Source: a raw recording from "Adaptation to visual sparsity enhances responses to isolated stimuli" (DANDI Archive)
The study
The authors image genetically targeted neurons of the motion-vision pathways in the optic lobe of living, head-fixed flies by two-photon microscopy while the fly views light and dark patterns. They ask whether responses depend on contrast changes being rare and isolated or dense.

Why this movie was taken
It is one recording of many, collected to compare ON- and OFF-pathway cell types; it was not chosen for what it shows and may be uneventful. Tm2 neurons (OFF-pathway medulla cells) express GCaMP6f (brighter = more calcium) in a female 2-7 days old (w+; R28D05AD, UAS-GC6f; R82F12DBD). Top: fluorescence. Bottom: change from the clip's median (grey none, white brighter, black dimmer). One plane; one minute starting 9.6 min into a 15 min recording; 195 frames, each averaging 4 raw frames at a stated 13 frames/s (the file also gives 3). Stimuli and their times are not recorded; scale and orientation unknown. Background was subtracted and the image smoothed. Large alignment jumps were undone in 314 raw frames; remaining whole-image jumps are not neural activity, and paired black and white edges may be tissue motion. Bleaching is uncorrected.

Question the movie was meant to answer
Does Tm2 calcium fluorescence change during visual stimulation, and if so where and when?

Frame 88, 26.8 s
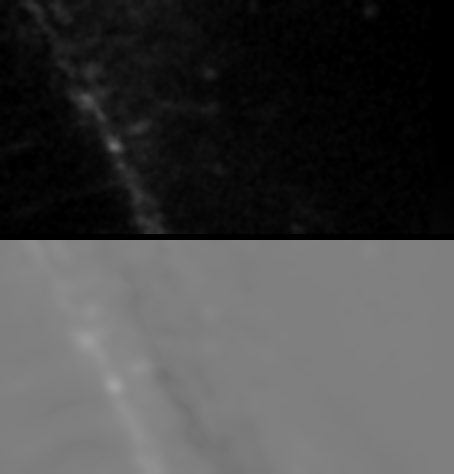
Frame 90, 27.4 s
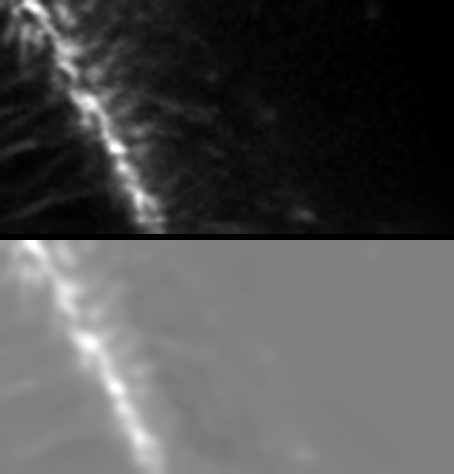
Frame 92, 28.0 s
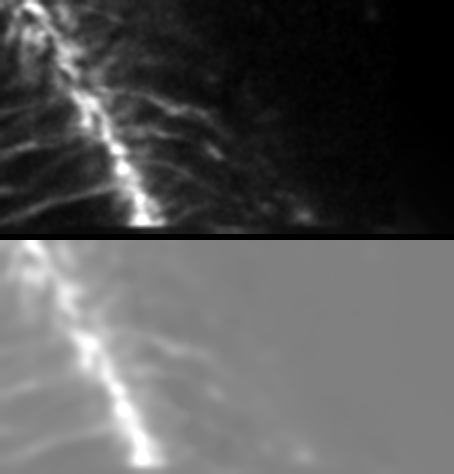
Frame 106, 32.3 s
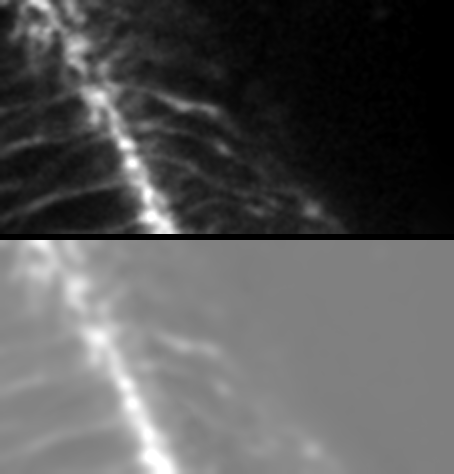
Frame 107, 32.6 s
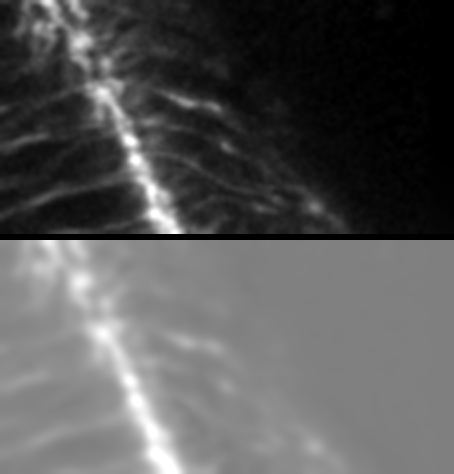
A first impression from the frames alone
Array-wide calcium surge with a plateau of about 20 s, unlike an ordinary Tm2 OFF response. Seen: after a quiet period, every visible stretch of the layer brightens about seventeenfold by 27.7 s, stays high without peaks or troughs, and returns to the quiet level by 59.7 s. At 36-40 s the layer pattern closely matches the early frames but is more than ten times brighter, so focus alone does not explain it. Known: Tm2 usually gives brief responses to isolated darkening, and GCaMP6f reports the end of calcium entry within about a second. Inference: either prolonged or very rapid OFF drive, or a depolarisation not caused by the display, such as a seizure-like or spreading depolarisation event. The participation of all columns and all compartments suits the second idea, but no other cell type, potential or potassium signal is recorded.

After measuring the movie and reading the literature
Twenty-second calcium flood across fly Tm2 cells
In one fly, once, every visible part of the sheet of Tm2 vision cells went quiet, then rose about twentyfold in calcium signal within a few seconds, stayed high for about 20 seconds and fell back, which may be a brief loss of normal electrical control in the brain, but the missing stimulus record means a response to the display cannot be ruled out.

This is one event in one fly, absent from five other movies. Its cause cannot be tested here: no stimulus log, voltage, potassium or reference colour exists.

What is seen is clear. Tm2 cells normally brighten briefly when their patch of the visual field darkens. For the first 7.7 s the layer is moderately active, with fluctuations shared by adjacent stretches but hardly between top and bottom. It then dims with a time constant of 0.31-0.40 s and stays dim for 17 s. From about 25 s it creeps upward, then climbs: 812, 2,049 and 4,786 units in successive frames. All 114 of 114 rows of the visible layer brighten more than tenfold; neurites on both flanks and the curved bundle follow within about 0.3 s. It stays above half maximum for 21 s and returns over some 10 s to near the quiet level.

Processing did not make it. Off-tissue noise shows unchanged detector gain, and spot A keeps its brightness; a second spot rose under twofold. The image drifts, partly through alignment, but at 36-40 s the same anatomy returns with the layer about 15 times brighter than when quiet. Averaging four frames does limit one claim: flicker at 3.25 Hz would vanish, so the smooth plateau excludes only slower modulation.

Cause is inferred. Quiet, slow then explosive rise, full recruitment, plateau and slow recovery resemble depolarisation of tissue more than a visual response. Nearest in print, fly brains deprived of oxygen show reversible potassium surges with slow, fast and slow phases (PMC3236231); locust ganglia fall silent before they depolarise (PMC5579280). A calcium view of one cell type would be the new part.

Evidence against this reading is substantial. Onset differs by only 0.24 s along the layer, where a wave at the locust speed should need about 2 s if beads mark columns. A visual-looking sweep in an Mi1 movie spreads over 0.51 s, so timing does not exclude the display. The stop at 8 s could end an epoch. I put anoxic or spreading depolarisation at about 40% and the display at about 30%, the rest being seizure, damage or neuromodulation.

The source paper could not be found, and the record mentions nothing similar. This may be a failing preparation. The stimulus log and the remaining minutes of this fly would decide it cheaply.

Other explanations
1. Display-driven response (long dark or rapid OFF epoch, or screen failure): about 30%. For: no log; abrupt stop at 8 s; near-synchronous onset like a full-field change. Against: about six times the earlier active level, 2 s ramp, almost no modulation, slow fall, 0 of 5 comparators. That Tm2 is transient is established knowledge, not tested here. Flicker at 3.25 Hz would be removed entirely by 4-frame averaging, and other fast flicker weakened, so a smooth plateau does not exclude a fast flicker stimulus.
2. Seizure-like discharge: about 10%. Against: no slow bursts; fast bursts would be hidden by averaging and by indicator saturation.
3. Local laser or mechanical damage or movement-linked release: about 10%; could trigger the leading explanation. For: drift from about 15 s, before the surge. Against: return to near the quiet level; part of the drift is alignment.
4. Strong neuromodulation: about 5%. Against: size and lack of modulation.
5. Focus, gain, display, splicing or projection artefact: under 3%. Against: stable variance/mean, spot A, same anatomy at 6-15x brightness. Spot B's rise is the one control that does not stay constant, but it rises under twofold, not 20-fold.
6. Indicator saturation flattening the top is likely under any cause.

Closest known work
Nearest: PMC3236231 (opened). Nitrogen anoxia or ouabain causes potassium surges in the fly brain (with a negative voltage shift under anoxia), slow-fast-slow rise, recovery in normoxia; brain too small to measure propagation. Same: abrupt reversible event with similar rise phases. Differs: deliberate insult and electrodes. Left as new, if the reading is right: an uninstructed event seen by calcium in one cell type with its spatial onset. That identity is unproven.
PMC5579280 (opened): locust chill coma; silence before depolarisation, about 1.8 mm/min. Differs: species, cold, electrical, much slower in-plane travel. It cites Spong 2016 (Drosophila spreading depolarisation), not opened.
PMC10683553 (opened): locust anoxic spreading depolarisation, electrical; no calcium imaging in the passages read.
PMC4749298 (opened): seizure-like synchrony by GCaMP5 in isolated larval CNS; repeated waves.
PMC8371135 (opened): ordinary visual responses of Tm2, Tm9 and CT1 in the passages read.
PMC12540463 (opened): zebrafish and mouse spreading depolarisation, electrical.

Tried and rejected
A fixed mask gave a false second jump at 35 s because the layer drifts through it; replaced by a band following the layer. Ridge slope is unreliable at frames 79-81; band dips near 22 and 33 s were not interpreted. Tracking hit its 12-row vertical limit, so vertical drift is a lower bound. Spot B: the first draft dropped it; it is trackable from about frame 74 and rises less than twofold over onset, now reported. Spot A was lost at frame 66. Border width was tried as a measure of alignment shift but varies without matching image shift at frames 115-133, so true tissue motion cannot be separated from alignment. Residual CV at 15-24 s (0.073) is contaminated by tracking. In the quiet period (9-15 s) the four lower stretches still co-vary (r 0.56-0.80) with small residuals (CV 0.028), so 'quiet' is not proof of silence. A classical travelling wave was sought and not found; the same rule detects the Mi1 sweep (0.51 s spread, 4.6 ms/row).

